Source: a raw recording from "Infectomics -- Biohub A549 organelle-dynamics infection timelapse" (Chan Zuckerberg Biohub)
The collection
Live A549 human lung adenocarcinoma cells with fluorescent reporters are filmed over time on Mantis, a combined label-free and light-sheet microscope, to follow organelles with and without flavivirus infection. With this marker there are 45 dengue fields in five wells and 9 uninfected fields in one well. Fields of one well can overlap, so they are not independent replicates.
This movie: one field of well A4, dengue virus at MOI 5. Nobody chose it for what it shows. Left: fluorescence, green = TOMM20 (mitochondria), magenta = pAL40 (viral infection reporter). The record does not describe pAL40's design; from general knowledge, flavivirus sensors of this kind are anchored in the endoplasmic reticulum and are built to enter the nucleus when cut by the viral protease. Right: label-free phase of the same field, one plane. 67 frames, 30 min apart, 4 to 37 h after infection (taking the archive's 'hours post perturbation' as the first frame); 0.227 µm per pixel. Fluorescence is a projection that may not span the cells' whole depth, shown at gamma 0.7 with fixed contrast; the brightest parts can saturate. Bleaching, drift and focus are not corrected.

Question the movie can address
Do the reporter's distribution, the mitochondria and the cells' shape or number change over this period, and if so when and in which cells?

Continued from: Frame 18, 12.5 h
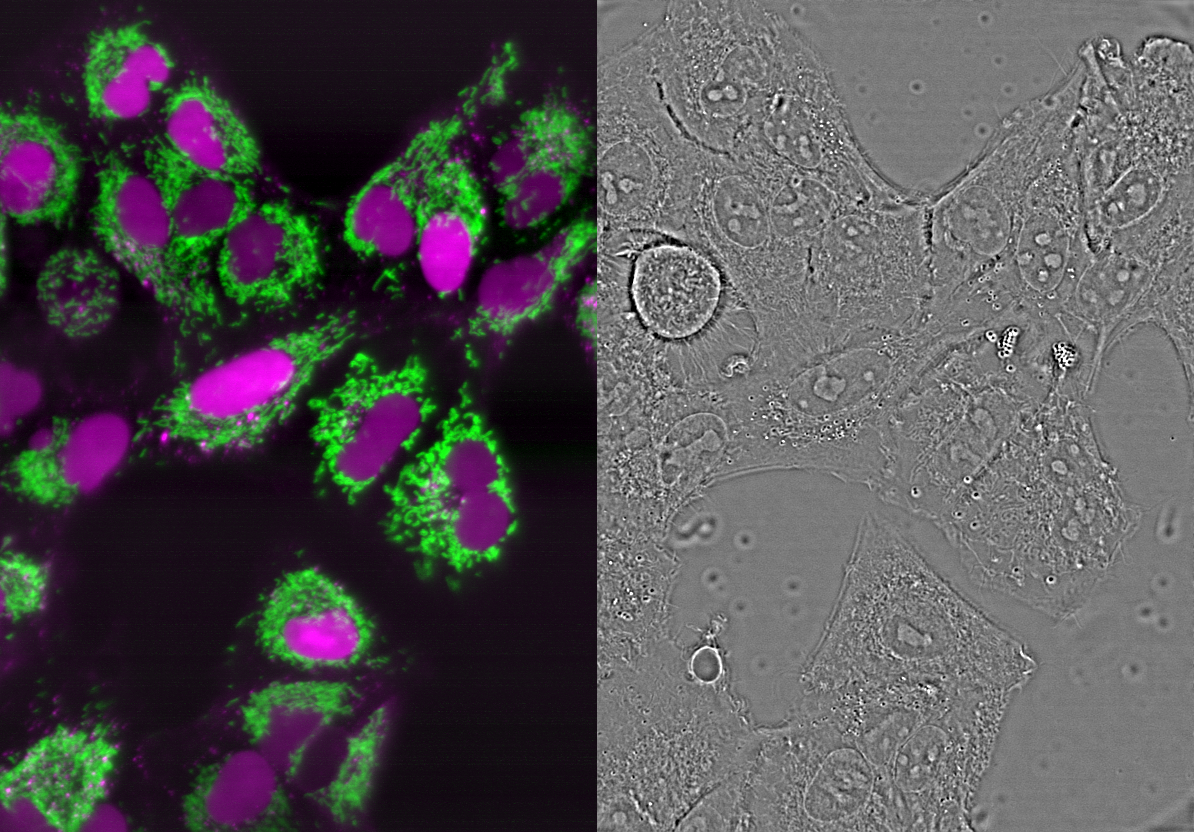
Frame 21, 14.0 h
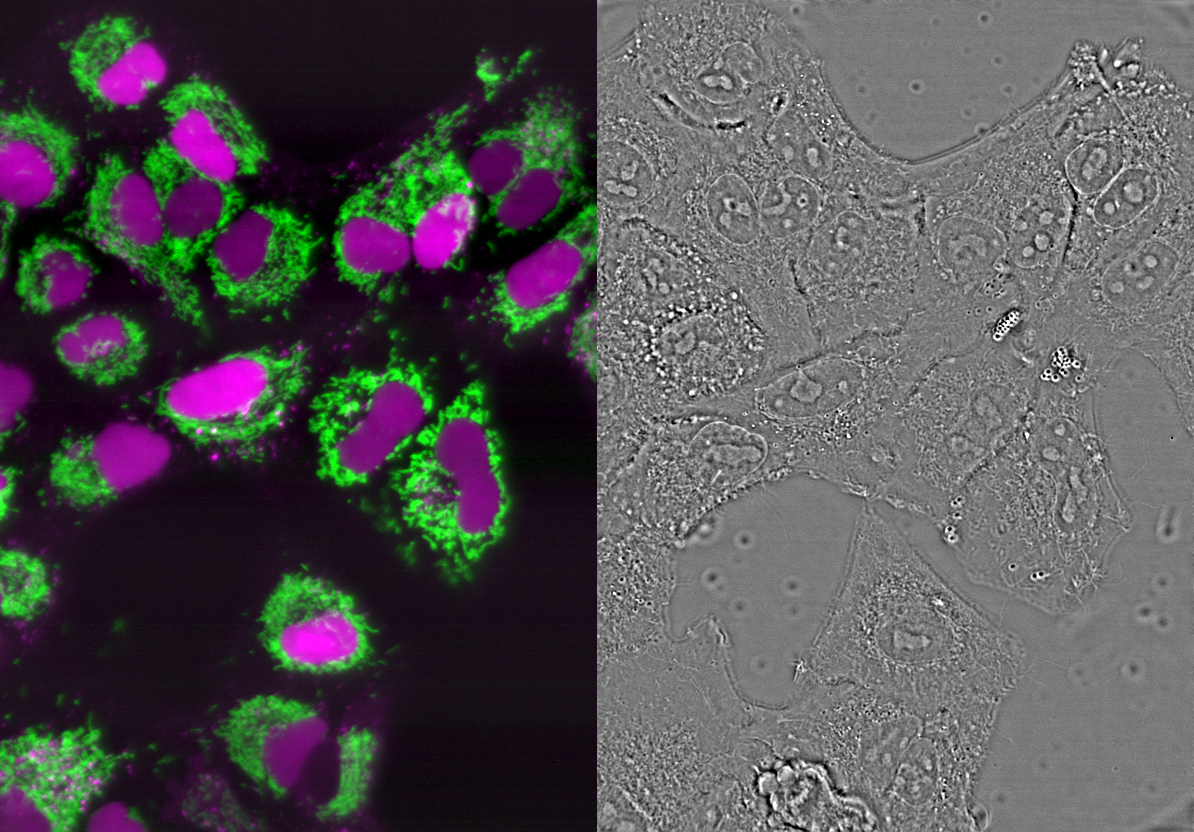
The cell that rounded at the inner edge of the upper island completes division by 13.0 h, and pAL40 is already concentrated in both new nuclei. This rapid return supports nuclear envelope breakdown, rather than reporter loss, as the cause of its disappearance at 12.5 h. By 14.0 h the daughters have flattened, with nucleoli reformed and mitochondria gathered around the nuclei.

A lower-island cell, spread with a clear nucleus at 13.0 h, is round by 13.5 h with bounded nuclear pAL40 gone. At 14.0 h its outline is contorted by blebs, which could be cytokinesis or the start of death; the next frames must decide.

pAL40 rises in the nucleus of the right-hand island's lower cell, while both nuclei of the binucleate cell above it stay dim, as do several upper-island nuclei. The elongated central cell keeps its very bright nucleus but draws mitochondria back from its extension, without evident fragmentation.

In the lower thick-mitochondria cell the mitochondrial band no longer splits the pAL40 signal, which fills one continuous, lobed nucleus.

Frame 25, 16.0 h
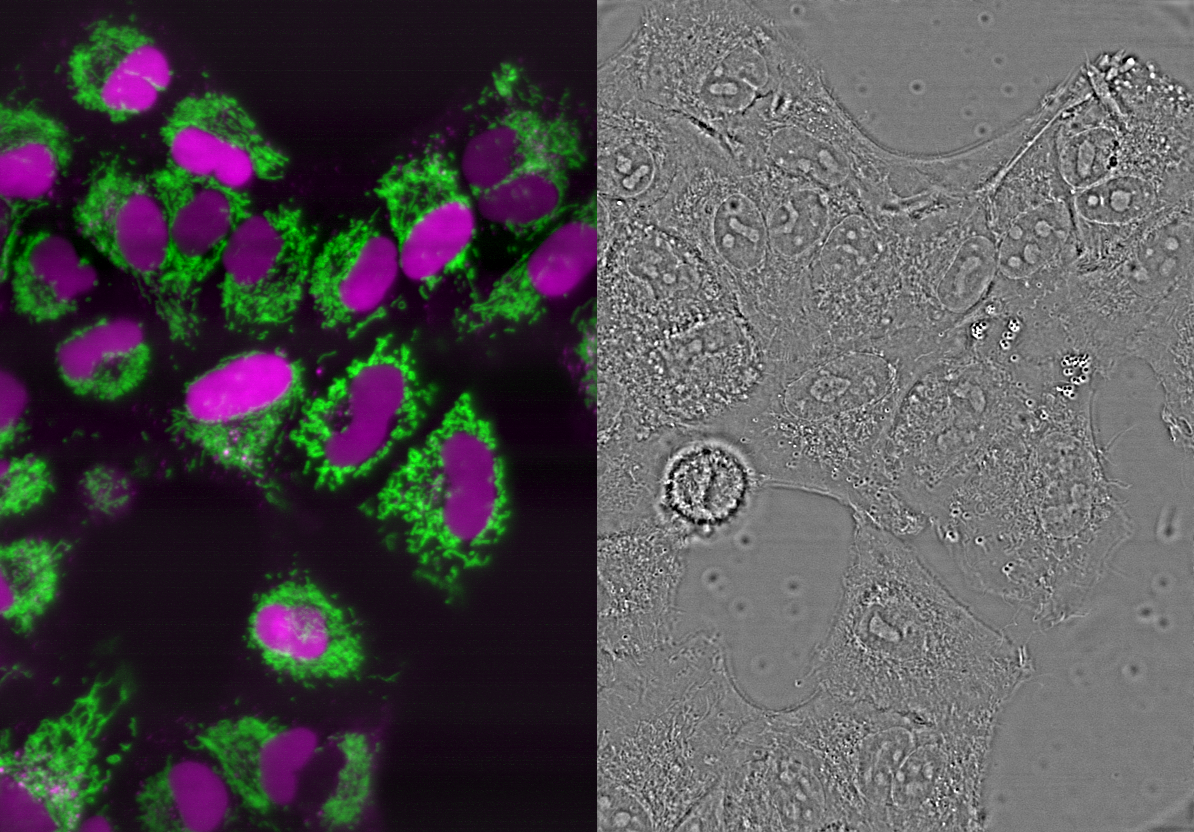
Division continues at 16 h after exposure. The lower-island cell that blebbed at 14.0 h was probably in cytokinesis: by 14.5 h a daughter has pAL40 back in a bounded nucleus, and by 16.0 h it has flattened, with mitochondria around the nucleus. Its sister probably lies at the edge of the field. A cell bordering the gap below the elongated central cell enters mitosis. It is spread at 15.0 h, thickens with fading nuclear pAL40 by 15.5 h, and is round at 16.0 h with a central bar in phase, probably the metaphase plate. Its dim fluorescence may partly reflect rounding out of the imaged depth, so it is not evidence of reporter loss.

The large lower-island cell extends mitochondria as long tubules toward its ruffling edge, probably along microtubules. The elongated central cell gathers its mitochondria on one flank of its still bright nucleus. The uppermost cell threads mitochondria across its nuclear notch. The bright-versus-dim pAL40 pattern persists, without mitochondrial collapse in the bright cells.

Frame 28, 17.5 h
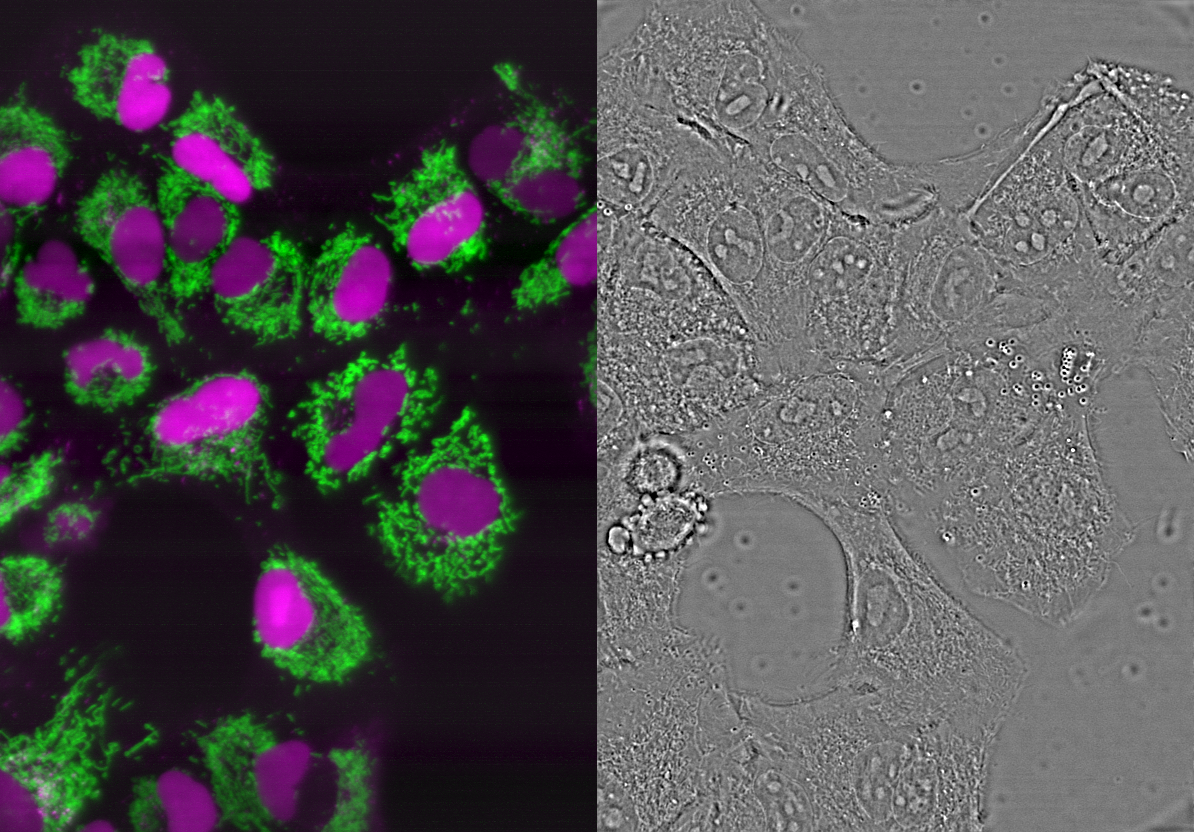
The mitotic cell beside the gap is now dividing. It stays round through 17.0 h as its central bar disappears from view, then becomes two unequal, adjoining bodies at 17.5 h. Blebs on the lower body resemble those of the lower-island division, so cytokinesis is likely, but death of that half is not excluded until the daughters spread.

Nuclei are also being reshaped. The elongated central cell's bright nucleus develops an indentation by 17.5 h, while fine mitochondrial tubules spread out again along the gap. A left-hand upper-island nucleus curves further around its mitochondria, and the lower thick-mitochondria cell's nucleus becomes rounder. That cell's nucleoli are hard to see in phase at 17.5 h, but its bounded pAL40 remains, so early prophase is only possible. Cytoskeletal or juxtanuclear ER forces could bend nuclei; viral remodelling is a guess.

The cell below the gap moves its bright nucleus to the gap-facing side, with mitochondria opposite. Bright and dim pAL40 nuclei still coexist, without mitochondrial collapse.

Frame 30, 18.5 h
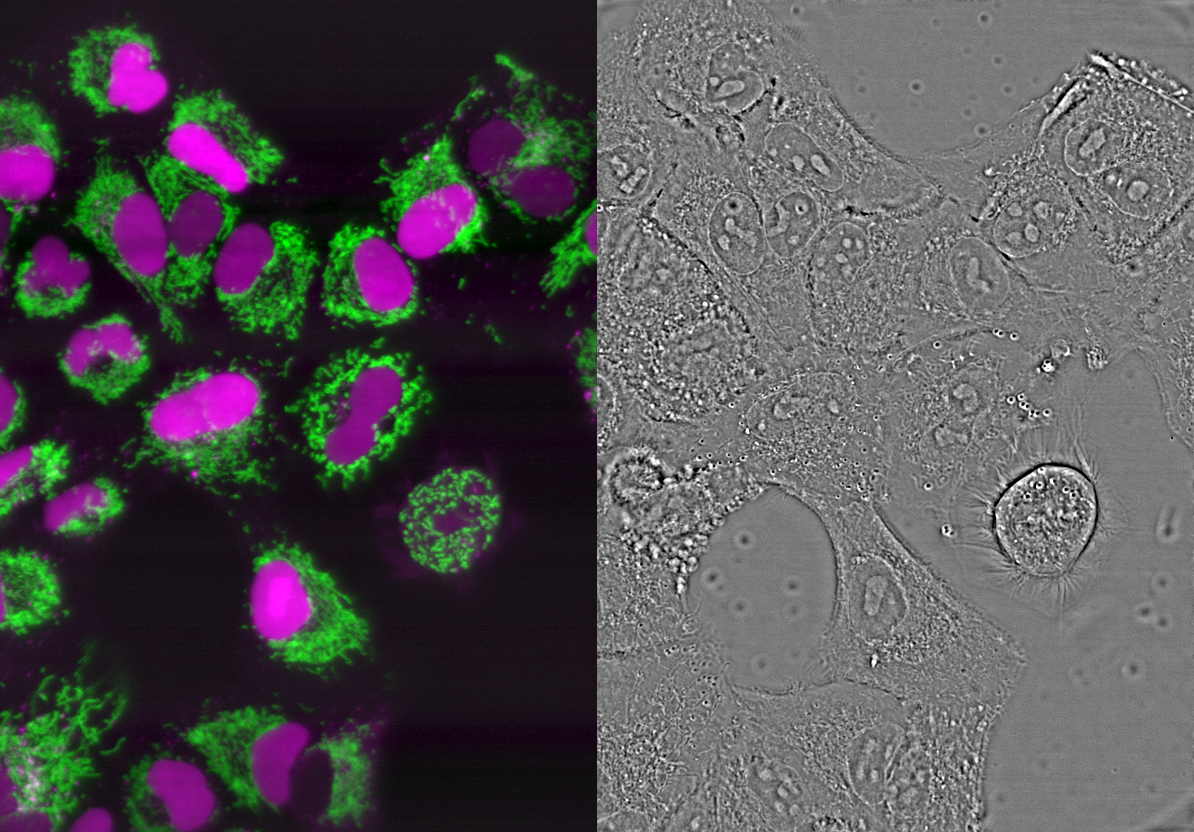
The lower cell of the thick-mitochondria pair enters mitosis, so its fading nucleoli at 17.5 h were probably prophase. Between 17.5 and 18.0 h it pulls in its broad, spread edge and rounds up, tethered by radiating retraction fibres, and it is still undivided at 18.5 h. Its bounded nuclear pAL40 disappears, probably as the envelope breaks down, and TOMM20 marks short pieces scattered around a clearer centre that chromosomes and spindle probably occupy. Its unusual mitochondria therefore did not prevent mitotic entry.

The cell beside the gap was dividing rather than dying. The larger, lower daughter spreads and pAL40 refills its nucleus by 18.0 h. Its smaller sister is still a round body in phase at 18.5 h, with no fluorescence that can be assigned to it, so it probably sits outside the imaged depth.

The other thick-mitochondria cell's nucleus narrows to a waist with mitochondria pressed against it, while the elongated central cell's nucleus looks creased into two lobes. Both keep nuclear pAL40, so mechanical bending is likelier than division. The large lower-island cell carries longer, looping mitochondria, possibly through fusion.

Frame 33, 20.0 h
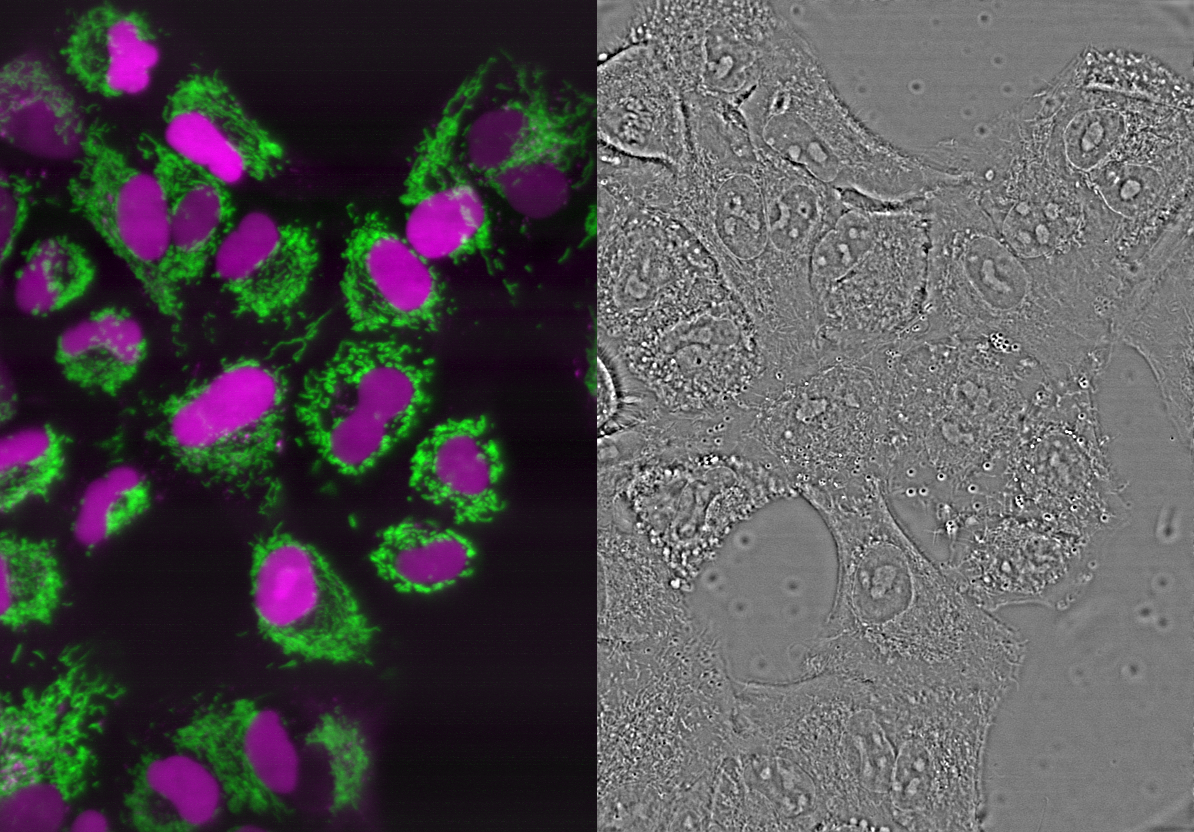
The lower thick-mitochondria cell divides successfully. It is still round at 19.0 h, but by 19.5 h two daughters are spreading behind blebbing edges, with pAL40 already in both nuclei. By 20.0 h the edges have calmed and each daughter has gathered short, thick mitochondria around its nucleus, so that form passes through division.

Two more cells at the left edge of the field probably enter mitosis between 19.5 and 20.0 h. The upper one rounds up as its bright nuclear pAL40 becomes dim and diffuse and its mitochondria disperse, consistent with nuclear envelope breakdown.

Nuclear bending is partly reversible. The remaining thick-mitochondria cell's nuclear waist widens and the elongated central cell's crease smooths, supporting mechanical deformation rather than division. The uppermost nucleus instead becomes more lobed, and a left-hand upper-island nucleus is pushed to one side as mitochondria fill the other. A juxtanuclear organelle mass could do this; viral ER remodelling is a guess.

Bright and dim interphase nuclei persist without mitochondrial collapse.

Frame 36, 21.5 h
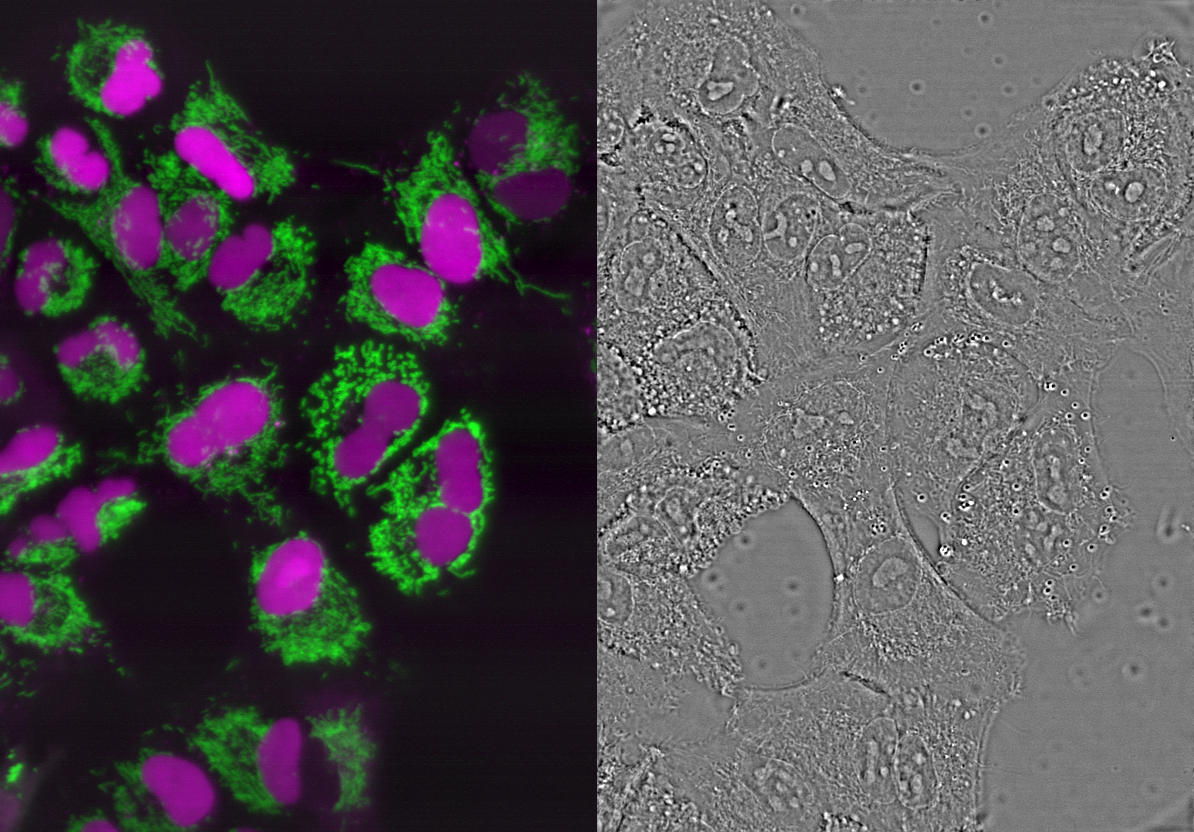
The upper cell that rounded at the left edge completes division. Two bodies are visible by 20.5 h, and by 21.0 h pAL40 is bright again in two new nuclei, fitting envelope reassembly and renewed import. By 21.5 h the inner daughter is spreading, its nucleus already notched.

The large lower-island cell abruptly withdraws its long mitochondrial tubules between 20.0 and 20.5 h, while a rounded body on retraction fibres appears at the field edge. Mitotic rounding is likely, but detachment or death is not excluded, as most of the cell is out of view.

The thick-mitochondria daughters move together. The upper one's nucleus develops a waist, and the elongated central cell's crease returns, so interphase nuclei are bent repeatedly. Beside the gap cell, a small pAL40-positive nucleus comes into view by 21.0 h with its own patch of mitochondria, and both are larger at 21.5 h. A second cell is therefore likelier than nuclear budding; it may be the gap cell's small sister flattening into the imaged depth, or another neighbour.

pAL40 dims modestly in a left-hand upper-island nucleus as that cell stretches, so flattening could explain it. Mitochondria stay tubular in most bright-nucleus cells.

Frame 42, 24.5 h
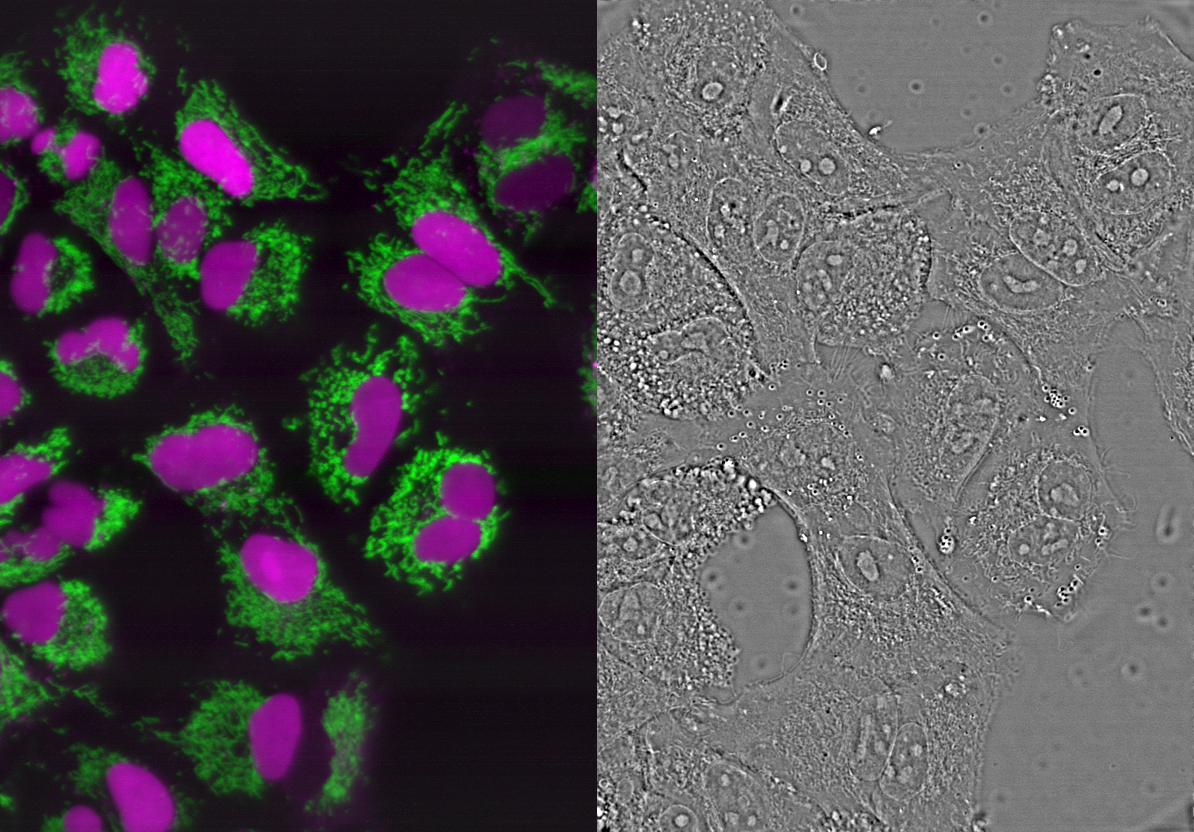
Nuclear shaping and cell repositioning dominate these three hours, and no clear mitotic rounding appears in view. The inner daughter of the left-edge division goes from a notched nucleus to one main pAL40-positive body plus a smaller, apparently separate one. A micronucleus is possible, as is a lobe joined by an unseen thin bridge. In several left-hand cells mitochondria crowd the concave side of displaced or kidney-shaped nuclei. In other work flaviviruses gather ER into a large perinuclear replication compartment [PMC10754076], which could push nuclei aside, but this is a guess here.

The elongated central cell's crease smooths again as its nucleus turns, supporting reversible bending. The thick-mitochondria daughters now share one mitochondrial ring around two adjoining nuclei, with no cell boundary in phase beyond a thin line between the nuclei, so late cytokinesis failure or tight overlap is possible.

pAL40 no longer climbs together in all cells. The elongated central nucleus, at its brightest before 19 h, keeps dimming, while nuclei that started later, such as the remaining thick-mitochondria cell's and one second-pair daughter's, still rise. Reporter turnover, flattening or bleaching may now outweigh import in the early responders. Both nuclei of the right-hand binucleate cell stay dim. Mitochondria remain tubular, without collapse or obvious cell death.

